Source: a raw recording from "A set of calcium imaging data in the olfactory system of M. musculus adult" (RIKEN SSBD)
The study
In vivo two-photon GCaMP imaging of the adult mouse olfactory system (sensory neuron cell bodies, their axon terminals in glomeruli, mitral/tufted cells), comparing activity during nasal airflow and during odors.

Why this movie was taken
One trial of many in a series on mechanosensory (airflow) responses; not chosen for what it shows, so it may be uneventful. It films olfactory sensory neuron cell bodies in the epithelium of a living mouse; the site and the odor (identity unknown) are inferred from the folder name "OE_odor". GCaMP (variant not recorded) brightens when calcium rises. Artificial sniffing, one cycle per 0.6 s (inferred). Stimulus times are not recorded; odor onset is put at about 49 s, an inference from sampled trials of the series. Both panels show the same 509 x 24 µm strip, 0.66 µm per pixel. Top: gray fluorescence, lightly smoothed. Bottom: dF/F against the 42-47 s mean, blurred 3 µm: black no change, red +18%, yellow +48%, white +90% or more, blue -15%, cyan -30%. 282 frames, 0.106 s apart, each the mean of 3 scans, covering 30.0-59.8 s of a 60 s recording. No motion or bleaching correction; airflow may move the tissue.

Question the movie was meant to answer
Does fluorescence of sensory neuron cell bodies change during artificial sniffing or around the presumed odor period, and if so where and when?

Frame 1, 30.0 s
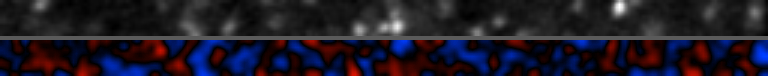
The strip crosses the olfactory epithelium of a living mouse, where the cell bodies of sensory neurons sit packed side by side. Each neuron sends a dendrite to the nasal surface, where its cilia carry typically one type of odorant receptor, and an axon to a glomerulus in the olfactory bulb. In other work, receptor activation raises cAMP through Golf and adenylyl cyclase III. Cation channels then open, chloride efflux amplifies the depolarization, and spikes admit calcium into the soma, which GCaMP reports. Some of these neurons also respond to air pressure, apparently through the same cAMP cascade, so each sniff could drive them without odor. The trial asks whether airflow, and later an odor at about 49 s, raises calcium here, and in which cells.

For now the population looks close to its reference state. A few somata glow brightly among many dim ones, which probably reflects differences in GCaMP expression, resting calcium or focal depth rather than firing. Relative to 42-47 s, small rises and falls are interspersed along the strip, without a strong soma-sized increase, as expected from noise and slight tissue movement. Weak activity could hide within this, and one frame cannot reveal a rhythm locked to the 0.6 s sniff cycle.

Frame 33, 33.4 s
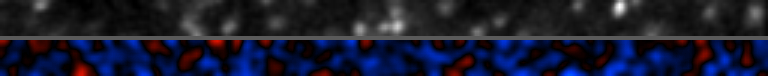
The sensory neurons stay near their reference calcium level through this interval, which should span five or six artificial sniffs. The same somata remain bright and the dim ones stay dim, and no cell body brightens and then decays as a spiking neuron's GCaMP would. Small rises come and go without holding to particular cells. By 33.4 s more of the strip lies slightly below reference, but the dip is shallow, ignores cell outlines and fluctuates between frames, so noise or slight tissue displacement explains it better than many neurons lowering calcium together.

This argues against large airflow responses in these cells, but not against weak or steady ones. GCaMP typically decays over a good part of a second, so calcium entering with each sniff could merge into a plateau with only a small ripple. If sniffing also ran during the 42-47 s reference, that plateau would largely cancel out of dF/F.

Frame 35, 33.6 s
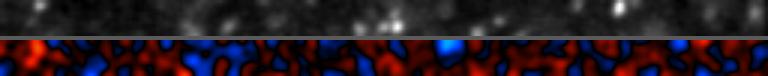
The tissue probably shifts slightly here, rather than the sensory neurons firing. Between 33.5 and 33.6 s, one dim soma right of the central cluster nearly fades into the background, falling roughly 20-25% below reference. In the same 0.1 s, a patch beside and below the bright soma near the left end rises by perhaps 30%, and much of the strip moves from slightly below to slightly above reference.

GCaMP can brighten quickly when spikes admit calcium, but it typically takes several tenths of a second to dim, so a soma losing this much in one frame has more likely slid out of focus. The rise beside the left soma fits a cell edge or process moving into the plane, although a brief calcium rise there cannot be excluded until its decay is seen. Airflow may be pushing the epithelium, but one step cannot tie the movement to a sniff.

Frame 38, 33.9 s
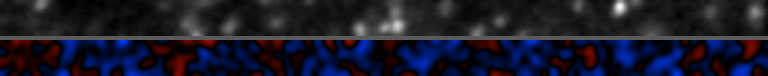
The epithelium appears to settle back after its brief shift, with no sign that a sensory neuron fired. The dim soma right of the central cluster, which had nearly faded out, is partly back at 33.7 s and close to reference by 33.8 s. A cell that vanishes and returns within about 0.3 s at its old brightness fits a soma leaving and re-entering the focal plane.

The patch by the bright soma near the left end weakens at 33.7 s, strengthens slightly at 33.8 s and is gone by 33.9 s. Calcium unbinding from GCaMP would more likely leave a smooth, slower tail, so this unsteady return supports movement plus noise, though a very small transient remains possible.

Most of the strip meanwhile slips from slightly above to slightly below reference, across somata and background alike, so a shared shift in focus or detected light explains it better than calcium. Airflow could be the push, but a single excursion shows no sniff rhythm.

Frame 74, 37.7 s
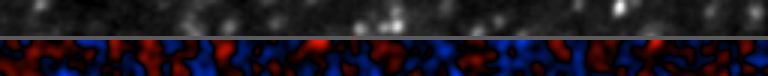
The sensory neurons remain near their reference calcium level for these nearly four seconds, which should include about six artificial sniffs. The bright somata hold their brightness, and the dim soma right of the central cluster stays visible, so its brief disappearance left no lasting change. Over the eight seconds from 30 s, however, the whole strip brightens and dims by about 0.7% once every 0.6 s. The sniff thus leaves a small rhythmic mark, buried in noise within any single frame. Dim background takes part along with somata, so airflow nudging the epithelium through the focal plane explains it better than shared firing.

One weak feature recurs: tissue beside and below the bright soma near the left end is often slightly above reference, so the earlier patch there may not have vanished completely. With no clear peak or decay, it probably reflects a small difference in tissue position from 42-47 s, though modestly higher resting calcium in a dim cell or process is possible. Any airflow response here must be weak, sustained or confined to cells outside this strip.

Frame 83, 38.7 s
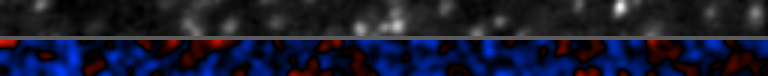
The sensory neurons still show no calcium response over this second, which should hold one or two artificial sniffs. The bright somata and the dim ones between them keep their places and brightness. The leftmost bright soma rises slightly at 38.4 s but is back near reference by 38.5 s, too brief for the lingering decay expected of GCaMP after spikes.

Much of the right half of the strip lifts a little above reference at 38.5 s, then most of the strip sits slightly below it at 38.7 s. The swing is shallow and takes in background as well as cells. Calcium clearance and GCaMP unbinding would hardly dim so many neurons together in 0.2 s, so noise or a small focus shift is likelier.

The tissue beside and below the left soma, often slightly raised earlier, is now mostly below reference, which weakens the idea of steadily higher resting calcium there.

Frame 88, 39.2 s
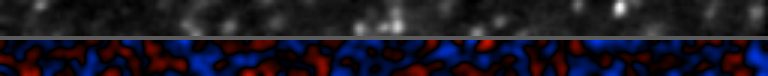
The sensory neurons stay at their reference calcium level through this half second, nearly one full sniff cycle, and no soma brightens and then decays as it would after a burst of spikes. The strip, mostly slightly below reference at 38.7 s, returns to an even mix of small rises and falls by 39.0 s. Cells and background take part alike, as they would if airflow shifted the tissue slightly in focus.

Tissue beside and below the leftmost bright soma lifts weakly at 38.8 s, largely sinks back at 38.9 s, lifts again at 39.0 s and then breaks up. Calcium binding to GCaMP should give a smoother rise and fall, so this flicker again argues against a response there. The broader lifts at 38.5 and 39.0 s fall where the 0.6 s rhythm running since 30 s predicts them. Two such swings would prove nothing alone, but they continue that rhythm, and their sharing with background favors sniff-driven movement over firing.

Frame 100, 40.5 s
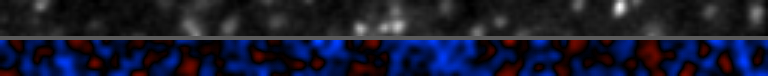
The sensory neurons still show no calcium response over about two artificial sniffs; the epithelium is instead making a small movement that repeats with the sniff. At 40.3 s much of the strip lifts slightly above reference, somata and background together, and by 40.5 s most of it lies slightly below. The leftmost bright soma rises and falls with its surroundings, without the lingering decay expected after spikes. The dim soma right of the central cluster instead dips during the lift, a weaker version of the pairing at 33.6 s, as a slight focus shift would produce.

The weak lifts at 38.5, 39.0, 39.7 (mainly the left half) and 40.3 s keep step with the 0.6 s sniff cycle, and averaging from 30 s shows the same pattern throughout. Some somata brighten in each cycle while others dim at the same moment. Cells filling with calcium would not be expected to move in exact opposition, so this is probably airflow tipping different cells into and out of focus. The swing across the strip is below 1%, and it gives no evidence of sniff-driven firing.

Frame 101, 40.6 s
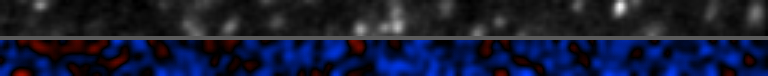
The sensory neurons show no calcium response in this 0.1 s step; the epithelium simply stays in the low phase that followed the weak lift at 40.3 s. More of the strip now sits slightly below reference, mostly by less than about 15%, across somata and the dim tissue between them, while the bright somata keep their places and brightness. The largest local changes include dim tissue right of the central cluster, where a small signal makes noise loom large in dF/F, so they do not mark a responding cell.

Tissue around the leftmost bright soma goes the other way and rises slightly, as it has several times before. A neuron beginning to fire there should keep brightening over the next few frames, but this patch is thin, irregular and no larger than earlier flicker. A slight tilt or focus shift of the tissue, plus noise, is the likelier cause.

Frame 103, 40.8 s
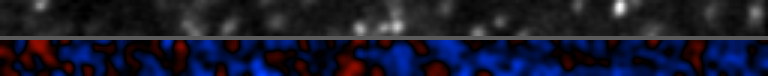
The sensory neurons still show no calcium response, and the test set up at 40.6 s went against firing near the leftmost bright soma. The rise around that cell largely vanished at 40.7 s and returned, a little stronger, at 40.8 s. Calcium-bound GCaMP would hardly drop out and recover within 0.2 s, so flicker or a slight shift of the tissue fits better.

At the central cluster, the upper soma rises weakly at 40.7 s and loses that by 40.8 s, while the cluster's left soma and the tissue beside it now rise by roughly 20%. The left soma's rise is only one frame old and no larger than earlier flicker, so it would count as activity only if it persisted and then decayed.

Most of the strip remains slightly below reference, though small rises are returning at its left end. This fits the low phase of the 0.6 s sniff rhythm easing before the next airflow nudge, in which the leftmost soma tends to brighten.

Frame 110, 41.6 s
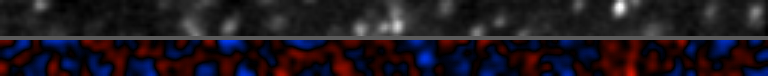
The sensory neurons still give no calcium response over this 0.8 s, slightly more than one sniff cycle. The central cluster's left soma loses its rise by 40.9 s instead of holding and decaying, so it fails the test set at 40.8 s. The leftmost bright soma and its edge are raised at 40.9-41.0 s, fade, rise again at 41.5 s and are gone by 41.6 s. That resembles a cell edge moving in and out of focus more than GCaMP's slow decay.

Somata and background lift together at 41.0 s, sink by 41.2 s and lift again at 41.5-41.6 s. Following the lift at 40.3 s, these swings stay in step with the sniff, as the strip has done since 30 s. The leftmost soma brightens with the same timing, so its repeated flicker is largely explained by airflow moving the epithelium rather than by its own calcium.

At 41.6 s, tissue just beside the brightest soma rises by roughly 20%. The soma itself changes little, so a small displacement is likelier than firing unless the rise persists.

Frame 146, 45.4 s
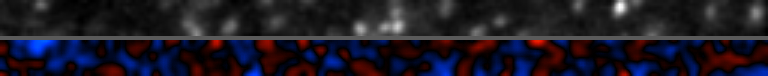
The sensory neurons still show no clear calcium response across these 3.8 s, about six sniff cycles. The rise beside the brightest soma at 41.6 s is weak by 42.2 s and has not built up by 42.8 s, so it fails the persistence test. Somata and background lift together over the middle of the strip at 43.5 s and lie slightly low by 44.7 s, again fitting a focus shift or noise.

The leftmost bright soma is the one to watch. It rises by roughly 20-25% at 43.5 s, is near reference at 44.1 s, then falls to about 15-20% below by 45.4 s, when it looks dimmer. A small calcium transient cannot be excluded, but the undershoot is better explained by this soma, cut by the edge of the strip, slipping partly out of view.

From 42 s the neurons are being compared with a mean that includes these very moments, so a steady airflow-driven plateau would cancel out.

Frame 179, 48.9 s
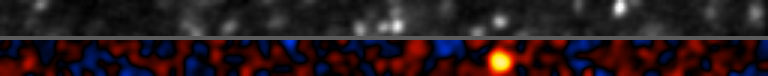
One sensory neuron now fires, the first convincing calcium rise in this trial. The small, dim soma midway between the central cluster and the brightest soma stays near reference through 48.2 s, begins to climb at about 48.4 s, and by 48.9 s stands roughly 60% above it and is visibly brighter. The rise fills that one cell body and is about twice the earlier flicker. Its neighbours, including the soma just beside it, change little, so a focus shift of the whole epithelium is unlikely. The smooth climb over half a second fits spikes admitting calcium faster than the cell clears it.

A single responder would fit one receptor type per neuron. The timing is close to the presumed odor onset at about 49 s, but that onset was itself inferred from signals in this series, so the match is not independent evidence. In three other trials of the series the same soma starts to rise at about 48.5 s. Such repeatability makes a spontaneous burst unlikely and points to a timed stimulus, probably the odor. A change in airflow cannot be excluded in the same way.

Elsewhere the shallow sniff-paced swings continue, and the leftmost soma's dip at 45.4 s is gone by 45.9 s.

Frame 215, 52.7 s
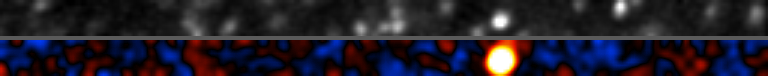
The neuron that began to rise at 48.4 s is clearly active, and its calcium climbs for nearly four seconds. It passes roughly 90% above reference by 49.5 s, completes nearly nine tenths of its rise by 50.8 s, and peaks only at about 52.2-52.5 s. Nearby somata stay near reference, so local displacement is unlikely. A calcium level still climbing this long implies that calcium keeps entering, so the cell is probably still spiking. Odor binding this cell's receptor, with cAMP signalling renewed by each sniff, is the likeliest cause.

A second, much weaker responder appears about a quarter of the way from the left end, in the upper part of the dim, winding group of cells or processes. A soma-sized spot there starts to rise at about 49.0 s, averages about 13% above reference from 49 to 51 s, with brief peaks near 30%, and falls to roughly 6% by 52-53 s. The same structure brightens at the same time in three other trials of the series, so this is probably a real response rather than flicker or a focus shift. It fades while the first neuron is still rising. The two cells may differ in receptor sensitivity or adaptation, although overlapping dim structures make the weaker time course less certain.

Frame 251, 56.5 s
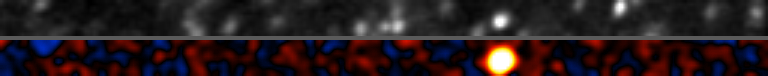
The responding sensory neuron stays strongly active, now about eight seconds after its rise began, but its calcium is past its peak. Its soma remains at least 90% above reference through 56.5 s. Yet its fluorescence has been falling steadily since about 53 s, and by 56.5 s it has lost roughly a fifth to a quarter of its rise. Three other trials show the same soma peaking and falling on nearly the same schedule, so this is a property of the response rather than a focus shift. Calcium feedback through calmodulin is known to inhibit the transduction channels (PMC7198493), so adaptation is one candidate; odor clearing from the mucus is another. Slow calcium removal from the soma could also contribute, so the decline does not show exactly when spiking slackened.

The weak responder in the upper part of the winding group stays a few percent above reference on average, well below its first two seconds. Some of this residue may be tissue drift, since the lower part of the group has crept upward since 30 s without any step. Dim tissue right of the active cell goes from slightly low to mostly slightly high by 54.0 s, then fluctuates without following cell outlines, which fits noise or movement.

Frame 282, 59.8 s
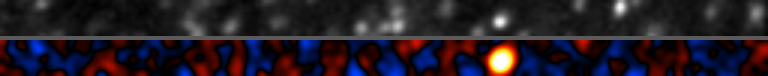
The responding sensory neuron continues to lower its calcium, though it is still strongly active when the recording ends, about 11 s after its rise began. The fall that set in at about 53 s goes on without a break, and by 59.6 s the soma has lost roughly 40% of its rise, while its centre stays at least 90% above reference. At 58.7 s the soma is already dimmer while much of the strip is slightly raised, so a shared focus shift does not explain the decline. A decay lasting some 12-14 s is far slower than GCaMP releasing calcium. It suggests drive waning through adaptation of transduction or odor clearing, or slow clearance of calcium from the soma; the movie cannot separate these.

Throughout the decline the soma carries only a faint ripple at the sniff rate, about 1% of its brightness. The ripple has the same timing as the movement of the whole strip and is no larger than before the rise, so no separate burst of calcium per sniff can be seen.

The winding group falls near reference by 58.7 s, jumps in patches at 59.3 s and loses that by 59.8 s, as movement would produce. Its upper part has averaged about 5% above reference since 56 s, a small remnant of the response near 49-51 s.

Overall, one neuron responds strongly and a second weakly near the presumed odor onset, and no soma shows convincing sniff-locked calcium.

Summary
Olfactory sensory neurons convert odor, and in some cells air pressure, into spikes through cAMP signalling. Spikes admit calcium into the soma, where GCaMP reports it. From 30 to about 48 s this population stayed near its reference calcium level. The strip brightened and dimmed by about 0.8% with each 0.6 s sniff, background included, and some somata dimmed as others brightened. This fits airflow moving the epithelium; one dim soma vanished and returned within 0.3 s around 33.6 s.

One dim neuron, midway between the central cluster and the brightest soma, began to rise at about 48.4 s. It stood about 60% above reference by 48.9 s, passed 90% by 49.5 s and peaked at about 52.2-52.5 s. It then fell steadily from about 53 s, losing roughly 40% of its rise by 59.6 s, yet was still at least 90% above reference at 59.8 s. The long climb implies continued calcium entry, most likely odor acting on this cell's receptor. A second, soma-sized spot in the upper part of the winding group nearer the left end rose by about 13% from 49 to 51 s and had fallen to about 6% by 52-53 s. Both responses recur in three other trials of the series.

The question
Partly answered. Around the presumed odor period the answer is yes for two places. One soma is unremarkable at 45.4 s, raised at 48.9 s, and bright from 49.5 s to the last frame at 59.8 s. A second, weak responder is raised mainly from 49 to 51 s. Tissue beside the central cluster's left soma also rose by about 5%, too little to be sure of. Recurrence across trials makes spontaneous firing unlikely. The link to odor still rests on a presumed onset that was itself inferred from signals, and no odor-free trial was available. The sniff rhythm in the strip did not change in size across the rise, which gives no sign that stronger airflow caused it.

For sniffing, fluorescence does follow the 0.6 s cycle from 30 s to the end, but as a small shared movement: every part of the strip moves with it or directly against it. No soma shows a rhythmic calcium rise beyond this. That rules out large sniff-locked responses in these cells, but not weak ones. A steady airflow plateau would cancel in the 42-47 s reference, and no airflow-free period is available for comparison.

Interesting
1. The two responders differ in time course: the strong one climbed for nearly four seconds and declined over some 12-14 s, while the weak one faded by half within about three. Receptor sensitivity, adaptation, odor retained in mucus or calcium clearance could each contribute. I am confident of the strong cell's curve and less so of the weak one's, where dim structures overlap. Varying odor concentration and duration while measuring odor in the nose would help.

2. The strong responder began dim, while the brightest somata never responded. Resting brightness may therefore reflect expression, focal depth or resting calcium more than responsiveness. With one odor this is tentative. An odor panel, with forskolin to raise cAMP and a co-expressed calcium-insensitive marker, would show whether the bright cells can respond.

3. The epithelium moves with each sniff, probably by less than 0.1 µm sideways, and this alone makes single somata flicker by several percent. It could mimic mechanosensory signals, both rises and falls. I am confident of the rhythm, which repeats in all four trials, and fairly confident that it is movement. Recording airflow alongside a calcium-insensitive marker, with sniffing on and off, would separate movement from calcium.

